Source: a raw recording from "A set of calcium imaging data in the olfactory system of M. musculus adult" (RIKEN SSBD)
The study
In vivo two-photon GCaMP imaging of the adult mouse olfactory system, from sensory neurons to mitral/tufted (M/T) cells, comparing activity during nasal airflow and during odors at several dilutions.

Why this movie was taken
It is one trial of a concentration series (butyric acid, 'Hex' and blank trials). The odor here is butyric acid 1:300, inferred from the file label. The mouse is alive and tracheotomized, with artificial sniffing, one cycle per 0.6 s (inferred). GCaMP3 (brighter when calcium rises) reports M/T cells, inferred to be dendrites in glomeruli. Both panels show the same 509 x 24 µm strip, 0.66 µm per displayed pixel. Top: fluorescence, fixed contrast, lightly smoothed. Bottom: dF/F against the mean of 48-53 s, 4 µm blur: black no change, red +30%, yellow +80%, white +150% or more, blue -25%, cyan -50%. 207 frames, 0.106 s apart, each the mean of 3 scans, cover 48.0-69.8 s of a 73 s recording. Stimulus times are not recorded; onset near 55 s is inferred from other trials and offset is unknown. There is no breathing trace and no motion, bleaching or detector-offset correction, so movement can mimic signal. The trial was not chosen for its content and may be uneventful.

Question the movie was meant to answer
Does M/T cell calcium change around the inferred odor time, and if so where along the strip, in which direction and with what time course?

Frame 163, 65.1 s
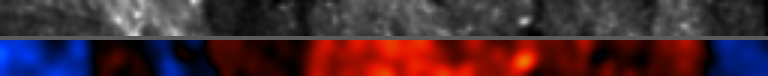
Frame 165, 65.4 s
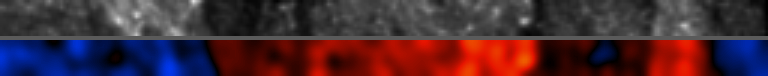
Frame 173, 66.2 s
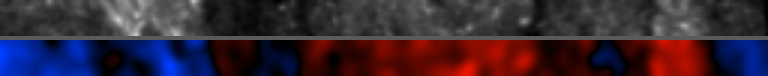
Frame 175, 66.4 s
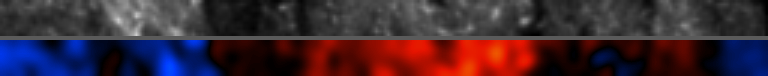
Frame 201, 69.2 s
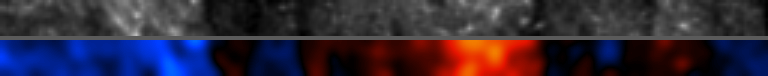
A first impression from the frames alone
The glomerulus that adapted most during odor is re-excited sniff by sniff after it. Frames and notes: M/T dendrites here fall from about +130% to +25% during odor. From about 65 s they climb again, with peaks of +31%, +44%, +52% and up to +61-66% and rising troughs, while the middle, far-end and edge territories fade or stay low. The border stays sharp and the texture brightens in place, so a strip-wide brightness change is excluded. The notes report no such rise in the blank and a similar one after 'Hex'. A rebound in the most adapted glomerulus, still growing at the end about 8 s after apparent offset, suggests a slow circuit or receptor process. Inference: receptors recovering from adaptation while residual odor remains, release from presynaptic inhibition, or external tufted cell amplification.

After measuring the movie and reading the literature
A fatigued smell glomerulus recovers after the odor
In one glomerulus (a relay station for smell signals) of one mouse, output neurons responded strongly to an odor, faded before it apparently ended, then became active again with every sniff in all 4 odor recordings opened and not in the 1 blank; for the one odor given at three strengths, a stronger odor gave more fading and a bigger comeback.

What cannot be tested comes first. There is no sensory-axon recording, odor trace, valve time or repeat trial, so mechanism is inferred, from one glomerulus in one mouse.

What is seen is solid. Mitral/tufted dendrites in glomerulus R peak at +122% to butyric acid, are at +29% before the presumed odor end, touch +14%, then climb sniff by sniff from +24% to +58%. In fixed windows they go from +20% to +41% while three neighbouring territories fall. The strip does not move sideways and its mean brightness falls.

It appears in 4 of 4 odor trials and not in 1 of 1 blank. Over three Hex doses, weak to strong, R fades by 50, 72 and 98% and then rises by 10, 14 and 36%. Dose goes with file order, so an order effect is possible.

The wider claim fails. Across other territories, fading does not predict rebound (Spearman 0.23, p = 0.34, n = 19 without R). At the weakest Hex dose two less-adapted glomeruli rise more than R, and x 188-214 fades more without reliable recovery. R has the largest rise in 3 of 4 trials. I therefore keep a claim about R only.

After Hex, two other glomeruli stay raised and sniff-locked, so R rejoins an after-response they never lost. Exhausted sensory input recovering in lingering odor is the simplest account (about 55%). With butyric acid no other territory shows a growing response, so a circuit OFF response remains open.

Timing points another way. After Hex, R's sniff peaks return to pre-odor airflow timing (within about 0.01 s) and differ from timing during odor by 0.035-0.086 s in 3 of 3 trials; in butyric acid they match neither. Weak odor or airflow-driven excitation could do this.

The data reduction is unlikely to have made the rise. Each frame averages three scans (0.106 s) against a 0.6 s sniff, and the rise spans many sniffs and appears in both panels. The dF/F offset changes its size, not its direction. The excerpt ends at 69.8 s of 73, so the end of the climb is unseen; a single plane cannot exclude depth movement.

Nearest opened paper: PMC13066794 shows long post-odor activity in mouse glomeruli, in sets largely separate from those excited, and leaves concentration untested. PMC8059884 shows strong-dose adaptation and loss of inhalation coupling. What is left is a dose-graded return of one excited glomerulus. The source paper could not be opened and may plot it.

Decisive tests: repeats in shuffled dose order, sensory-axon imaging, a nostril photoionization trace, and fast clean-air flushing after odor.

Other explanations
1. Circuit OFF response: release from lateral or presynaptic inhibition, or intrinsic M/T rebound. About 27%. For: persistent glomerular OFF activity is known in mouse; the butyric rise is R-specific; no fading-rebound rule across other glomeruli. Against: in Hex trials the middle glomerulus is weak (+10 to +19% peak), so release from that neighbour is not needed; R is excited, not inhibited, by the odor. Inhibition from outside the strip is untested.

2. Enhanced response to airflow, or sensory-neuron after-excitation, with no odor left. About 13%. For: with Hex the late sniff phase equals the pre-odor phase (differences +0.001, -0.002, +0.013 s, 95% intervals about +/-0.02 s) and differs from late-odor phase by +0.086, +0.053, +0.035 s, intervals excluding 0 in 3 of 3. Against: in butyric acid the late phase is 0.089 s earlier than baseline (interval about +/-0.03 s), so the match fails in 1 of 4 trials, although that baseline modulation is tiny. Weak odor could also give the same phase.

3. Second odor pulse or leak at 65 s. About 3%. Gradual over many sniffs and dose-dependent; no simultaneous onset elsewhere. Cannot be excluded without an odor trace.

4. Motion, focus or display artefact. About 2%. No lateral drift, neighbours falling, absent in blank, four odor trials.

5. External tufted amplification: untestable here, not a complete alternative.

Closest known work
Nearest opened: PMC13066794 (passages read): mouse M/T glomerular dendrites and locust neurons. Same: long glomerular activity after odor end, with odor timing checked by photoionization detector. Differs: ON and OFF sets largely separate and anticorrelated, whereas R is strongly ON and then active again; it says concentration scaling was not tested. What is left as new: one ON glomerulus that fades and returns, with a three-dose gradient for one odor and sniff-level timing, in one mouse.

PMC8059884 (passages read): glutamate onto M/T dendrites; high dose gives adaptation and loss of inhalation coherence, and some responses outlast odor. No return after offset in the passages read. It cites Lecoq 2009 for peripheral adaptation (PMC6666444, not available).

PMC4585128 (passages read): M/T glomerular habituation attributed to sensory neurons; minutes-long recovery, no rebound in passages read.

PMC3578271 (passages read): OFF responses in 2% of responding glomerular regions; rebound in odor-inhibited juxtaglomerular cells.

PMC9925048 (passages read): locust sensory neuron offset motif, which follows inhibition.

PMC6397952, M/T cells coding concentration steps, and PMC8369031, adaptation review: passages read; different time course or no direct case.

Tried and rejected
Lateral drift and whole-strip brightness: rejected. Release from the middle glomerulus as a necessary cause: rejected. A general rule that more fading gives more rebound: not supported without R (0.23, n = 19), and reversed in sign at Hex 1:2700; my earlier Spearman 0.63 is withdrawn. 'Unique to R': holds for butyric acid, not for Hex 1:900 or 1:2700. Minimum-based rebound sizes are biased upward (0.02-0.14 even in the blank), so fixed windows are used; in those, Hex 1:900 rises from the early window only (+14%, and -0.4% from the later window). Per-movie phase periods drifted and were replaced by 0.599 s. In butyric acid R's late phase differs by 0.26-0.29 s, almost half a cycle, from its odor phase; unexplained. The blank is not wholly quiet at about 55.5-61.2 s (x 38-70 up, 188-214 down), perhaps valve flow or contamination; R does not change.

